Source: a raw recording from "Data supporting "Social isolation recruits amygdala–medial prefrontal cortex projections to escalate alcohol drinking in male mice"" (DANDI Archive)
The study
The authors ask how social isolation and the pathway from basolateral amygdala to medial prefrontal cortex affect alcohol drinking and neural responses to alcohol and social contact in male mice.

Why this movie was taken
It is one of many miniscope recordings from cued two-bottle and resident-intruder tasks; it was not chosen for what it shows. This session offers 10% sucrose versus water, not alcohol, during social isolation. Male mouse Cohort13b-M1-3 moves freely while prelimbic (medial prefrontal) cortex is imaged by one-photon miniscope through a GRIN lens. GCaMP7f brightens when a neuron is active. Left: background-filtered fluorescence. Right: rise above each pixel's 25th percentile in the clip, a difference and not dF/F. The clip runs 0 to 59.7 s in 200 frames, about 0.3 s apart, each averaging 3 raw frames. Cue light at 9.8 s (trial 12 of 30) signals about a minute of access to both bottles; 70 sucrose licks from 21.2 to 32.3 s, no water licks, no optogenetic stimulation. Scale unknown. Brief events are blurred by averaging; the 8-bit source looks band-pass filtered; motion and bleaching are uncorrected; the animal is not shown.

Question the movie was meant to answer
Does prefrontal activity change around the cue and sucrose licking, and if so when and in which parts of the field?

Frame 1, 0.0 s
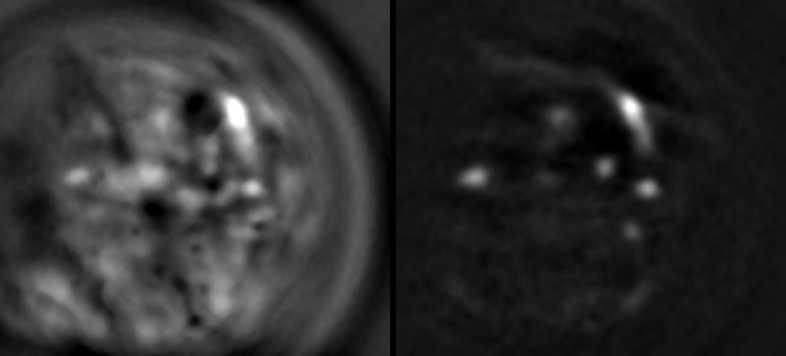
Prelimbic cortex is between trials here, with a few neurons active and most of the field near its own baseline, about 10 s before the cue light. This region consists mainly of excitatory pyramidal neurons restrained by local interneurons. From other work, it combines basolateral amygdala input about value with thalamic and hippocampal signals, and helps guide reward seeking through outputs to striatum and amygdala. When a neuron fires, calcium enters and GCaMP7f brightens, then fades over a fraction of a second or longer after a burst, so each spot reports recent spiking rather than single spikes. Dark round and linear gaps in the filtered image are probably blood vessels absorbing light.

The cue and the sucrose licking that follows test whether these cells respond to a predictive signal, to consumption, or to neither. Before either, about five compact, soma-sized sites stand above baseline, some only weakly, scattered through the middle of the field, which fits sparse ongoing firing. The strongest signal is an elongated streak beside a dark round structure, probably a vessel. It could be an active cell with a process or overlapping cells, but the depressed signal around it and the faint arc leading into it mean tissue movement may contribute. Without the animal in view, what drives this activity is unknown.

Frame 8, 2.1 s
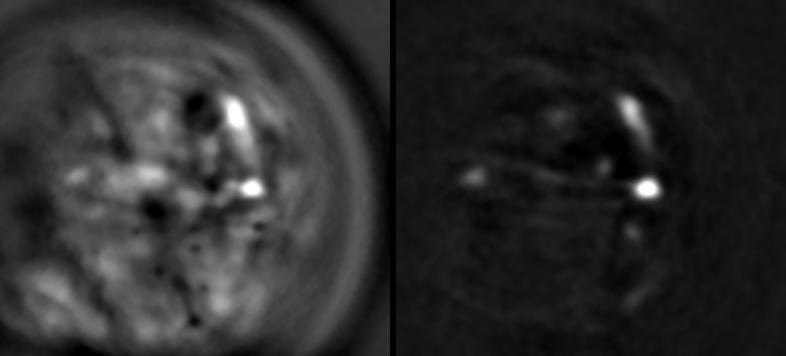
One prelimbic neuron enters a burst while several others wind down, so the active set is turning over cell by cell about 8 s before the cue. The compact cell below the streak brightens slightly by 0.6 s, then climbs steeply from about 1.2 s to become the brightest site. A rise lasting a second or more suggests repeated spikes adding calcium faster than it is cleared, rather than one spike.

Meanwhile the far cell on the opposite side, the small cell near the vessel and the streak all fade gradually, probably as firing tapers and pumps and buffers remove calcium. Opposite changes in neighbouring cells argue against a common brightness drift; whether inhibition links them cannot be told.

The streak dims in place, which favours decaying calcium over tissue movement as its main source. The faint arc beside it weakens as similar thin lines appear near the bursting cell; these may be filtering or optical effects, so I would not call them neurites.

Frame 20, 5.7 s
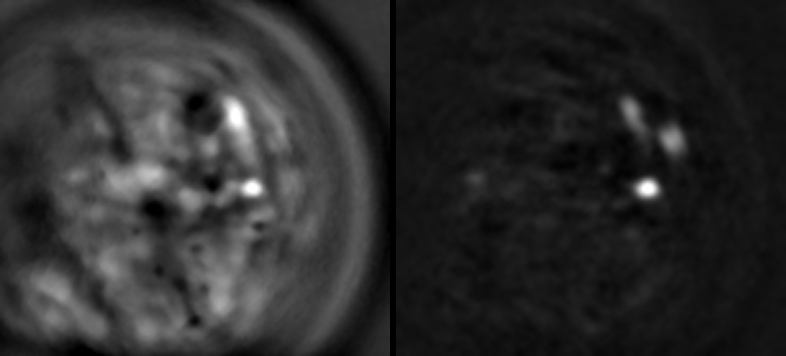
A second prelimbic neuron is recruited while most of the earlier group falls quiet, so the small active set keeps turning over about 4 s before the cue. The new cell lies beside the streak, away from the vessel. It is clear by 4.5 s and still brightening at 5.7 s, a gradual climb that fits accumulating spikes. Its dimmer, broader outline suggests it lies deeper or out of focus.

The cell that burst earlier remains brightest, but display saturation hides its decline: judged from its unsaturated rim, it peaked near 2.4 to 3.0 s and has lost about a fifth by 5.4 s. GCaMP7f usually fades within about a second of brief firing, so this cell is probably still spiking at a falling rate or slowly clearing a large calcium load. The streak continues its slow decay in place, and the small cells sink close to baseline.

The thin lines fade while the burst cell stays bright, so they are not simply its optical halo. This turnover precedes the cue, so later single-cell onsets alone cannot establish a cue response.

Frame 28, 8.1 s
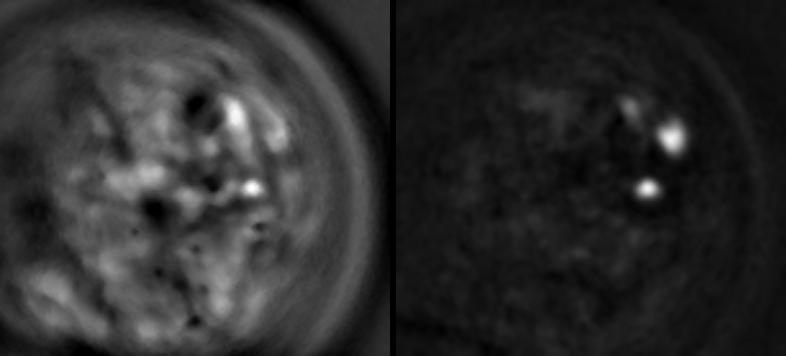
The lead in this small active set passes from one prelimbic neuron to another, still before the cue. The cell beside the streak keeps brightening until about 7.8 s, then levels off and now matches or exceeds the earlier burst cell. A climb of over 3 s, far slower than GCaMP7f's own rise, points to sustained or accelerating spiking, with the plateau probably marking calcium entry coming into balance with clearance. Its earlier dimness therefore reflected an early stage of the rise and is not evidence of depth, although its broad outline could still mean it is out of focus.

The burst cell and the streak both decline smoothly, with time constants of roughly 8 to 9 s and 6 to 7 s. Tapering firing in each is possible, but two cells fading at such similar slow rates could also share slow calcium clearance, so the decay alone does not show how their firing ends. The far cell nears background. A very faint, diffuse rise farther into the field could be out-of-focus neuropil, but it is too weak to call.

With the cue 1.7 s away, activity remains confined to a few cells.

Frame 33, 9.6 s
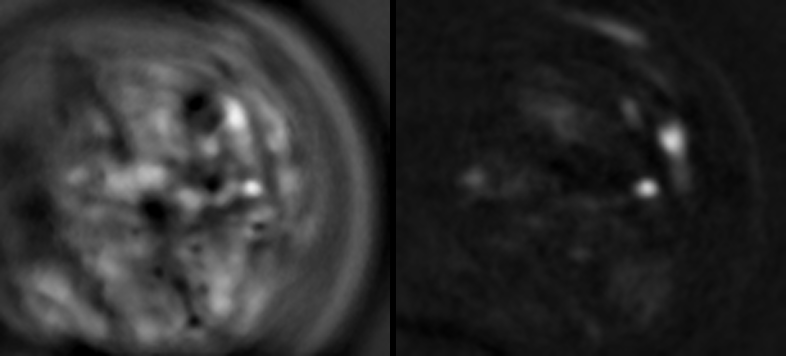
Several parts of prelimbic cortex begin to rise together just before the cue, while the two leading neurons wind down. Both fade slowly in place from 8.1 s, as calcium is cleared. By 9.6 s the far cell on the opposite side, active at the start, brightens again, a tail appears below the leading cell, and a diffuse patch strengthens farther in. Another diffuse patch, in the lower field, starts to rise at about 9.3 s. The tail could be a neighbouring neuron or a process of that cell. The patches are probably out-of-focus cells or neuropil.

This near-synchrony hints at shared input or a change in the animal's behaviour. The vessel and bright cells hold position, which argues against a large tissue shift. A streak near the lens edge grows from about 8.4 s; it may be an active cell stretched by lens aberration, or an edge artefact.

The edge streak and the lower-field patch start clearly before the cue. The far cell's rise falls in the frame that averages about 9.6 to 9.9 s, so its order relative to the cue is uncertain.

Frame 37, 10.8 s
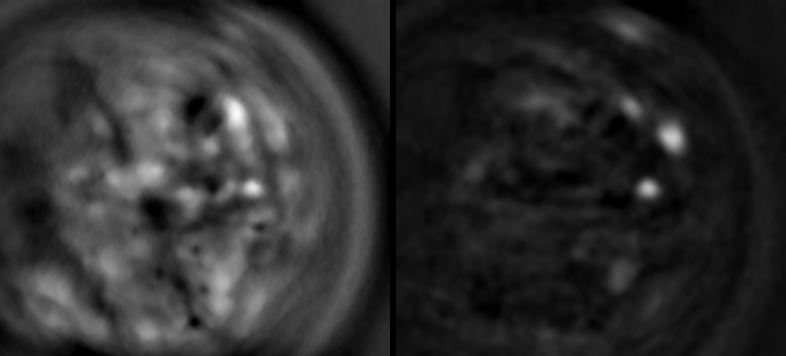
Prelimbic cortex shows no field-wide activation in the first second after the cue, but most of the sites that rose just before it keep building or hold. The lens-edge streak climbs steadily through 10.8 s. The diffuse patch in the lower field, already rising before the cue, narrows from 10.5 s to a soma-sized spot that stays bright, so a neuron there is probably active. The far cell on the opposite side dips only part of the way back. These carry on a change that began before the cue, so the cue need not have caused it.

The tail below the leading cell does fade, while its neighbour stays bright, which favours a separate cell or process. The two leading neurons decline slowly, as before.

The streak beside the vessel brightens from about 10.2 s, perhaps renewed spiking. At 10.8 s dark and light bands appear across the field and around the streak, which suggests slight tissue motion, possibly because the mouse moved. Part of the streak's gain may therefore be displacement. With one trial, a cue response remains unproven.

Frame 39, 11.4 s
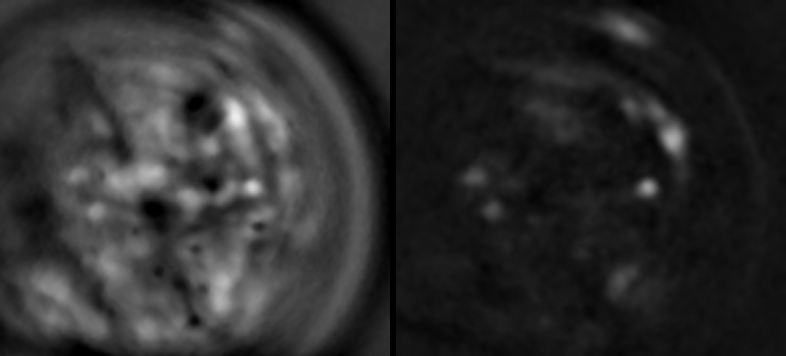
A few prelimbic neurons become active 1.3 to 1.6 s after the cue, while the two earlier leaders keep winding down. On the opposite side of the field, one soma-sized site strengthens from 10.8 s and a neighbour joins it by 11.4 s. Another compact site appears between the streak and the leading cell, and the tail below that cell faintly returns. These are probably separate cells starting to spike, though the sites crowded around the leader could include processes or overlapping neurons.

The bands across the field vanish by 11.1 s and the streak dims with them, so its earlier gain was probably partly displacement. A faint arc at 11.4 s follows the lens curvature and may be optical or a new small shift, which makes the onsets around the leader less certain than the opposite pair.

The timing allows a delayed cue response or activity tied to movement, but similar onsets occurred before the cue, and licking is still about 10 s away.

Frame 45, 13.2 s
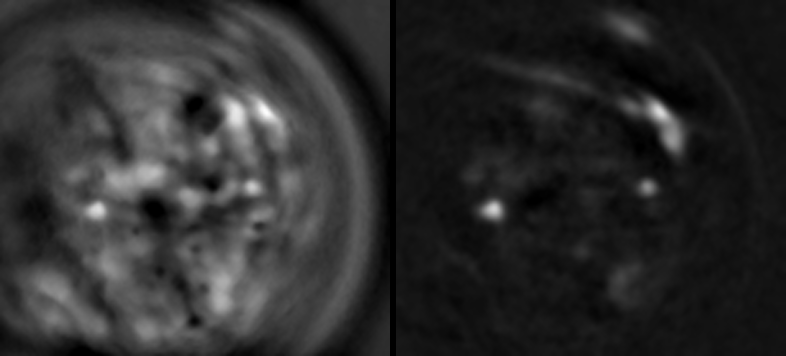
Two prelimbic sites become strongly active about 1.6 to 3.4 s after the cue, while most of the field stays quiet. The compact site between the streak and the leading cell, just visible at 11.4 s, climbs steadily to a peak near 12.9 s and overtakes the leading cell. On the opposite side of the field, the lower neuron of the recent pair hovers at a low level until 12.6 s, then brightens steeply by 13.2 s, as a burst of spikes would do. Its neighbour, the far cell, fades instead, so the pair was not locked into shared activity.

The streak beside the vessel stays level, so the new signal is a separate cell rather than renewed spiking there. An arc running into this cell sharpens and a dark band deepens outside it at the same time, and the whole field sits displaced by a few hundredths of a soma's width, so a small tissue shift may add to its rise. The compact burst cell holds position and keeps fading.

The lower neuron's burst is therefore the cleaner event. It could be a late cue response or reflect movement, but comparable single-cell bursts preceded the cue, and licking is still 8 s away.

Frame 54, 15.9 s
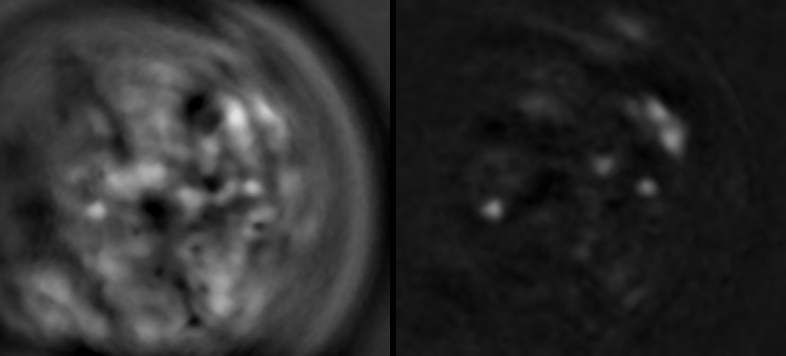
One prelimbic neuron fires again about 5 s after the cue while the rest of the active set winds down, so cells are still turning over one at a time. This is the small cell near the vessel that was already active at the start of the recording and then fell quiet. It is barely detectable at 14.4 s, clear by 15.0 s and then roughly level through 15.9 s, which suggests a quick onset followed by continued modest spiking.

The neuron that burst on the opposite side fades steadily from 13.2 s without a second rise, so its burst was probably a single bout. The earlier burst cell declines even more slowly.

The arc and the outer dark band fade along with the cell between the streak and the leader. That cell outlasts the arc, however, and the leading cell beside it becomes at least as bright, leaving real calcium signal in both.

A faint diffuse patch near the vessel peaks around 14.4 s, probably out-of-focus tissue. With licking still 5 s away, nothing here looks like a population-wide response.

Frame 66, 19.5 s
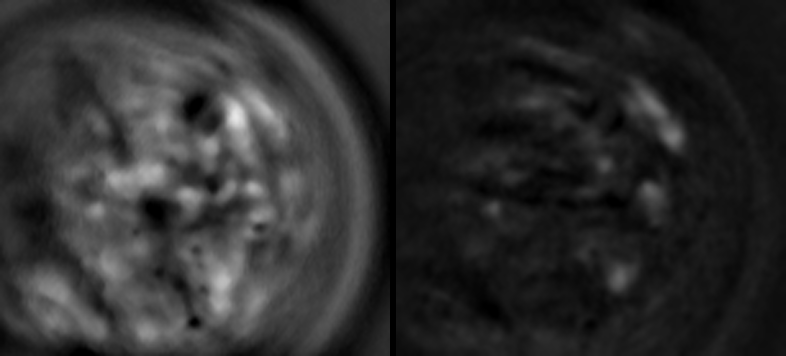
Two prelimbic sites become active about 2 s before the first sucrose lick, after a stretch in which the existing set mostly wound down. The neuron on the opposite side of the field fades steadily, while the cell between the vessel and the burst cell holds until about 17.1 s before dimming, as expected if firing tapers and calcium is cleared.

The soma-sized site in the lower field, which was also active for a few seconds after the cue, brightens again by 18.9 s and peaks near 19.2 s. A broader signal then appears on and below the compact burst cell, probably from a neighbouring cell or process; it is well away from the tail seen around the cue.

Paired dark and light bands appear abruptly at 17.7 s, ease at 18.3 s and return, so the tissue is shifting, possibly as the mouse moves. Similar banding at 17.7 s produced neither new signal, which favours real spiking, though displacement may contribute. The sites could relate to approach or movement, but without the animal in view and with similar earlier onsets, a link to the coming licking is unproven.

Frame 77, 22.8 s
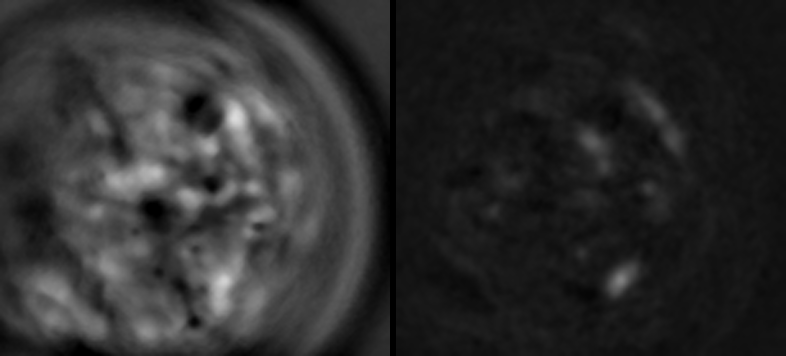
One prelimbic site in the lower field fires up again as licking begins, while the rest of the active set weakens. This site had dimmed to a low by about 21.0 to 21.6 s, then brightens by 22.2 s and is the strongest in the field at 22.8 s, 1.6 s after the first lick. A renewed burst is likely. Its outline is now more oblique, so an overlapping neighbour may contribute.

A second site, beside the vessel, rises earlier: it is clear by 20.7 s, about half a second before the first lick, together with the small cell below it. Both hold through 21.6 s and then fade, so they fit approach or lick initiation better than sucrose taste. The burst-cell region and the streak decline through licking onset.

The banding largely clears by 22.2 s, perhaps because the mouse steadies its head at the spout, so displacement is a weaker explanation for the lower site's rise. It was also active before licking, however, so one bout cannot establish a sucrose response.

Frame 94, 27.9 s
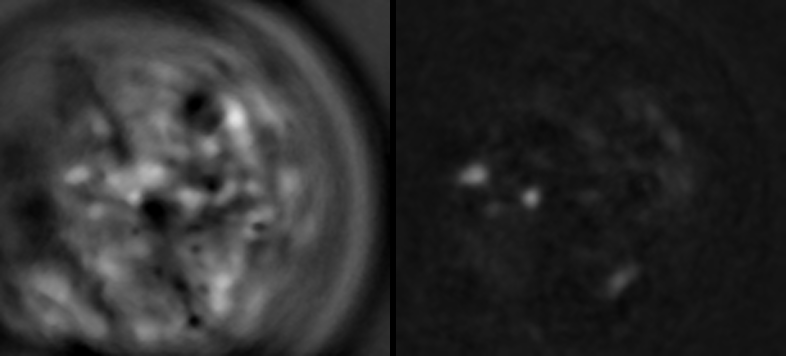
Prelimbic activity thins out as licking continues, to one of the quietest stretches so far, with only two or three sites clearly active. Two onsets come at different moments and no rise is shared across the field. A compact cell beside the central dark gap switches on between 23.7 and 24.6 s, about 2.5 to 3.4 s after the first lick, then dims slowly until about 27.3 s and begins to rebrighten. That abrupt rise and prolonged decay fit a strong burst with slow calcium clearance. The far cell, active at the start and around the cue, fires again between 27.0 and 27.9 s. It lay slightly below its reference level around 24.6 s, which mostly reflects its long fade and does not show a pause in firing.

The lower-field site stays strong until about 24.6 s and then fades, while the pair near the vessel sinks toward background. Its burst therefore does not track the whole bout, although it could still relate to early consumption.

The tissue is steady and both onsets are local, which makes displacement unlikely. Less banding also trims false signal, so part of the quiet may be optical. Staggered onsets could reflect taste, licking or ongoing turnover; one bout cannot separate them.

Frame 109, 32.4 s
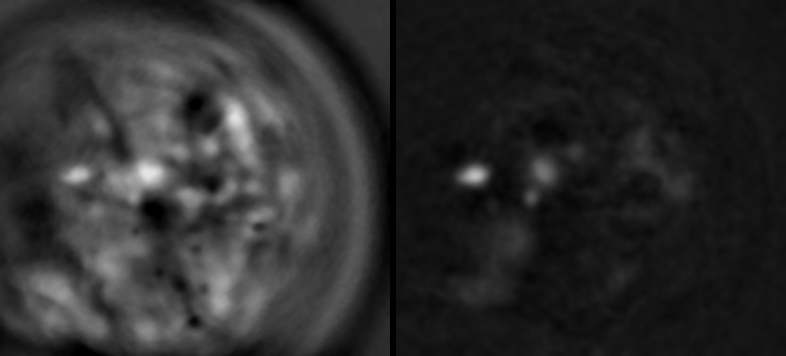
Several parts of prelimbic cortex become active together in the last second of the licking bout, after about three seconds of mostly one-by-one turnover. The far cell fades until about 31.5 s, has clearly rebounded by 31.8 s and is the brightest by 32.4 s, so this neuron probably fires a second, stronger burst within the bout. Because its recovery starts before the last lick at 32.3 s, stopping cannot be its sole trigger.

A broader cell next to the compact one emerges at 29.4 s and climbs for over 2 s, while the compact cell dims. That gradual rise during licking suggests accumulating spikes, and the opposite courses show two separate sources. The lower-field site nears background.

Diffuse patches in the lower field start to rise at about 31.5 s, also before the last lick, and are clear by 32.4 s, with weaker signal near the streak. They are probably out-of-focus cells or neuropil, which would fit shared input or a change in behaviour as the bout ends. The vessels hold position without banding, making a tissue shift unlikely.

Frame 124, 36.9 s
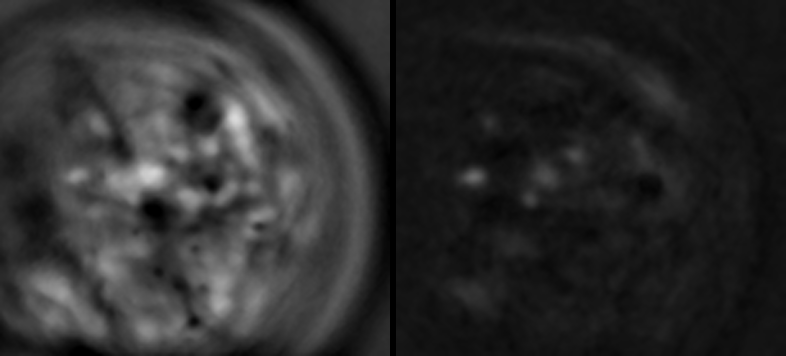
Prelimbic activity reaches a local peak just after licking stops, then winds down almost together. By 33.0 s, 0.7 s after the last lick, two more sites have joined: a compact cell next to the broad central cell, on its side toward the vessel, and a site at the lower part of the streak. The far cell also peaks then. No banding accompanies these rises, so real spiking is likely. The grouping seen at 32.4 s was therefore not a one-frame flicker.

From 33.9 s the far cell, the streak site and the central cells fade gradually over about 4 s, while one lower-field patch holds until about 35 s before easing. The fading is slower than GCaMP7f's usual decay after brief firing, but cells earlier in the recording faded at similar rates, so slow calcium clearance explains it as well as tapering spikes. Like the looser grouping around the cue, this cluster suggests coordinated activity, and it could reflect bout end, disengagement from the spout, movement or chance; one trial cannot separate these.

A faint site beyond the far cell appears by about 36.3 to 36.9 s. An arc along the lens edge strengthens too, which may be a slight shift, an optical effect or an active cell at the edge.

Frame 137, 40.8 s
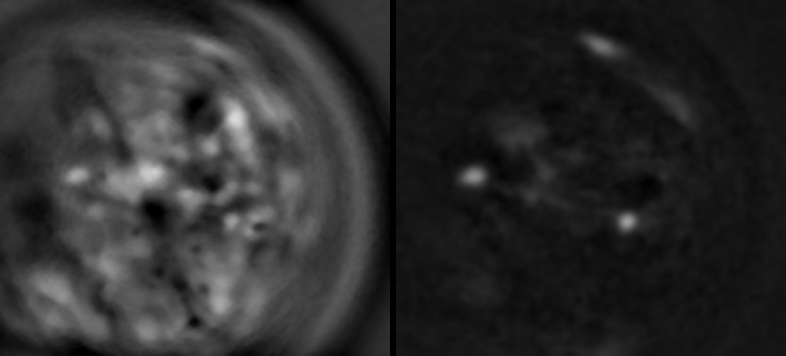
Prelimbic activity returns to cell-by-cell turnover as the cluster after licking dissolves. The far cell, already recovering at 37.5 s, brightens sharply by 38.1 s and then fades slowly, as after another burst. It also fired at the start, around the cue, during licking and around bout end, so this rise nearly 6 s after the last lick further weakens any reading of it as a specific sucrose or bout-end cell.

A compact neuron across the field, below the streak, starts at about 39.6 s, is clear by 40.2 s and strengthens by 40.8 s. The spot beside it that sinks below reference is where the early burst cell lay; that cell's long fade, or filtering, could cause this, so it is not evidence of inhibition. A diffuse patch near the far cell grows from about 37.8 s and levels off by 39.3 s, probably out-of-focus cells or neuropil, as the central cells keep fading.

The lens-edge arc resolves into two segments: one peaks near 37.8 s, the other near 39.0 s. Different time courses without banding favour active tissue stretched by lens aberration, at least in part.

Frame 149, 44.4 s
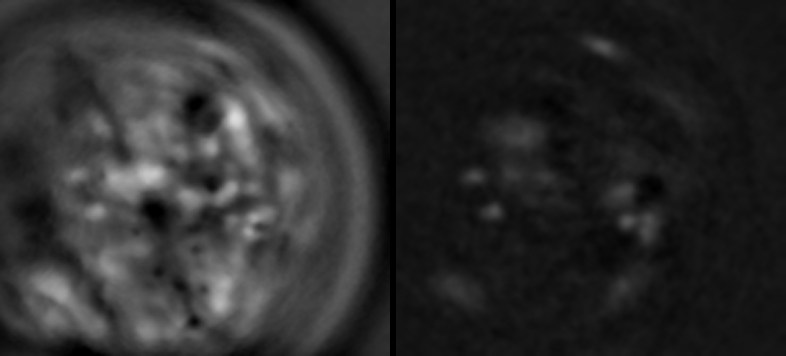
Two prelimbic sources switch on about 9 s after the last lick, and several diffuse regions then begin to rise together. The compact neuron just below the far cell goes from barely detectable at 40.8 s to bright at 41.4 s, then fades over 3 s, which fits a short, strong burst. It is the same neuron that burst at 13.2 s, after the cue and before any licking, so its firing is not tied to the end of drinking. Also at about 41.4 s, a broader source appears beside the compact neuron below the streak and builds until about 42.6 s while that neuron dims. Their opposite courses point to separate sources, probably neighbouring cells with different inputs.

By 44.4 s these cells and the edge arc have weakened, but the patch above the far cell strengthens, a site appears beside the below-streak pair, and two lower-field patches, faint at 43.8 s, become clear. No banding accompanies this, so shared input to out-of-focus cells or neuropil is plausible. It loosely resembles the 32.4 s grouping but comes without licking, so such clustering need not mark bout end. It still rests mainly on one frame.

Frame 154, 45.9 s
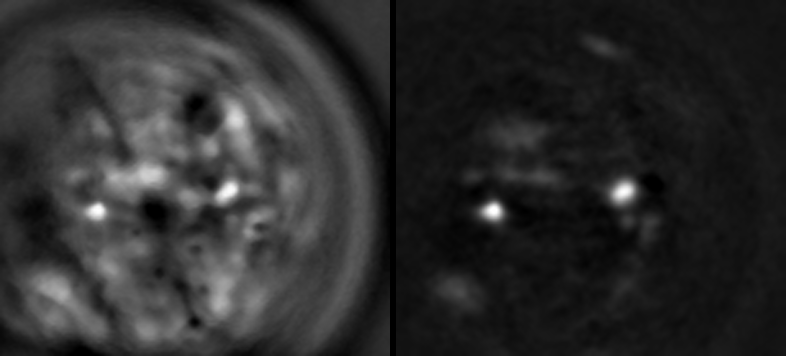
Two prelimbic neurons on opposite sides of the field burst strongly about 12 to 14 s after the last lick. The site beside the below-streak pair becomes a compact, soma-sized source that brightens steadily from 44.1 to 44.4 s through 45.9 s, probably as repeated spikes add calcium faster than it is cleared. The neuron just below the far cell stays dim until 45.0 s, then climbs steeply from 45.3 s in its second burst in about 4 s, and its third after the one at 13.2 s.

Their onsets differ by about 1 s, so this could be loosely shared input or coincidence. Both rise in place without banding, which makes tissue motion unlikely.

The patch above the far cell holds and one lower-field patch keeps brightening until about 45.9 s, so the grouping at 44.4 s was not a one-frame flicker, but the other lower-field patch fades after 44.7 s, as do the far cell and the below-streak pair. These bursts, among the strongest recently, come without licking, so strong firing here does not require sucrose consumption.

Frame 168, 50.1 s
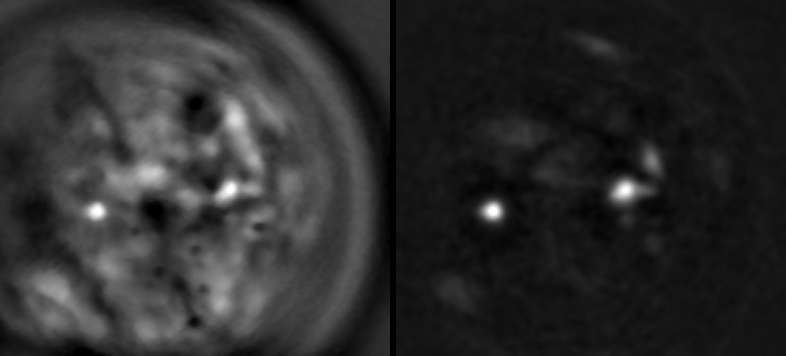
Two prelimbic neurons keep firing strongly about 14 to 18 s after the last lick while cells near one of them begin to join. The neuron just below the far cell dips slightly by 46.5 s, then rebrightens by 47.4 s, so it probably received a fresh run of spikes. The soma-sized neuron across the field peaks near 46.8 s. Display saturation masks what follows: judged from the unsaturated rims, by 50.1 s the first has lost about a fifth and the second about a third. Their different courses weaken the idea of one tightly shared drive.

Beside the second neuron, a spot below reference fills in at 48.6 s and looks like a short tail by 49.2 s while the neuron does not brighten. The spot is where the early burst cell fired at 2 s, so that cell has probably become active again; it is not a process of the soma-sized neuron. A separate neuron just beyond the streak's lower end, faint at 49.5 s, is clear by 50.1 s.

A source toward the lens edge first brightens at 47.4 to 48.0 s, together with faint bands, so displacement may contribute. Most diffuse patches fade. The bands ease before the other gains.

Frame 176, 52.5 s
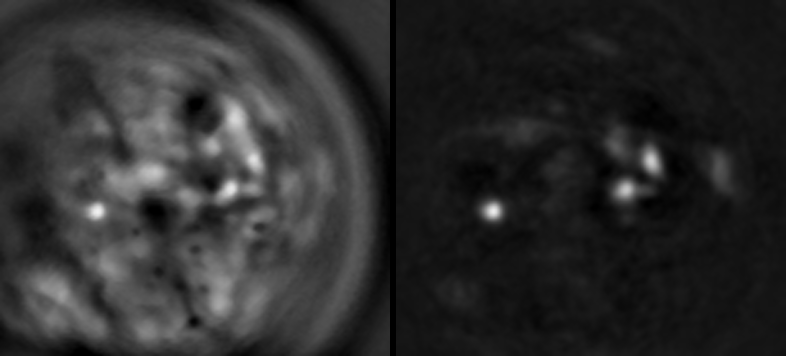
Firing shifts from the soma-sized neuron to the neuron beyond the streak's lower end about 18 to 20 s after the last lick, so prelimbic activity is again turning over between neighbours. The lower-end neuron climbs until about 51.6 s, then fades slightly. It lies about one cell width from the streak site that lit after licking, so it is probably a different cell. The soma-sized neuron and the reactivated early burst cell beside it dim together in place; cells across the field decay at similar slow rates, so a shared decline does not make them one cell.

The broader source toward the lens edge, which had sunk since its first rise near 48 s, brightens again by 51.0 s and peaks near 51.9 s. It is probably an active cell elongated by lens aberration. The neuron just below the far cell keeps fading.

A diffuse site beside the vessel appears from about 51.3 to 51.6 s, but thin lines and a dark patch outside the streak develop alongside it, so a small tissue shift may contribute. With no licking here, these onsets are better read as ongoing turnover than as sucrose responses.

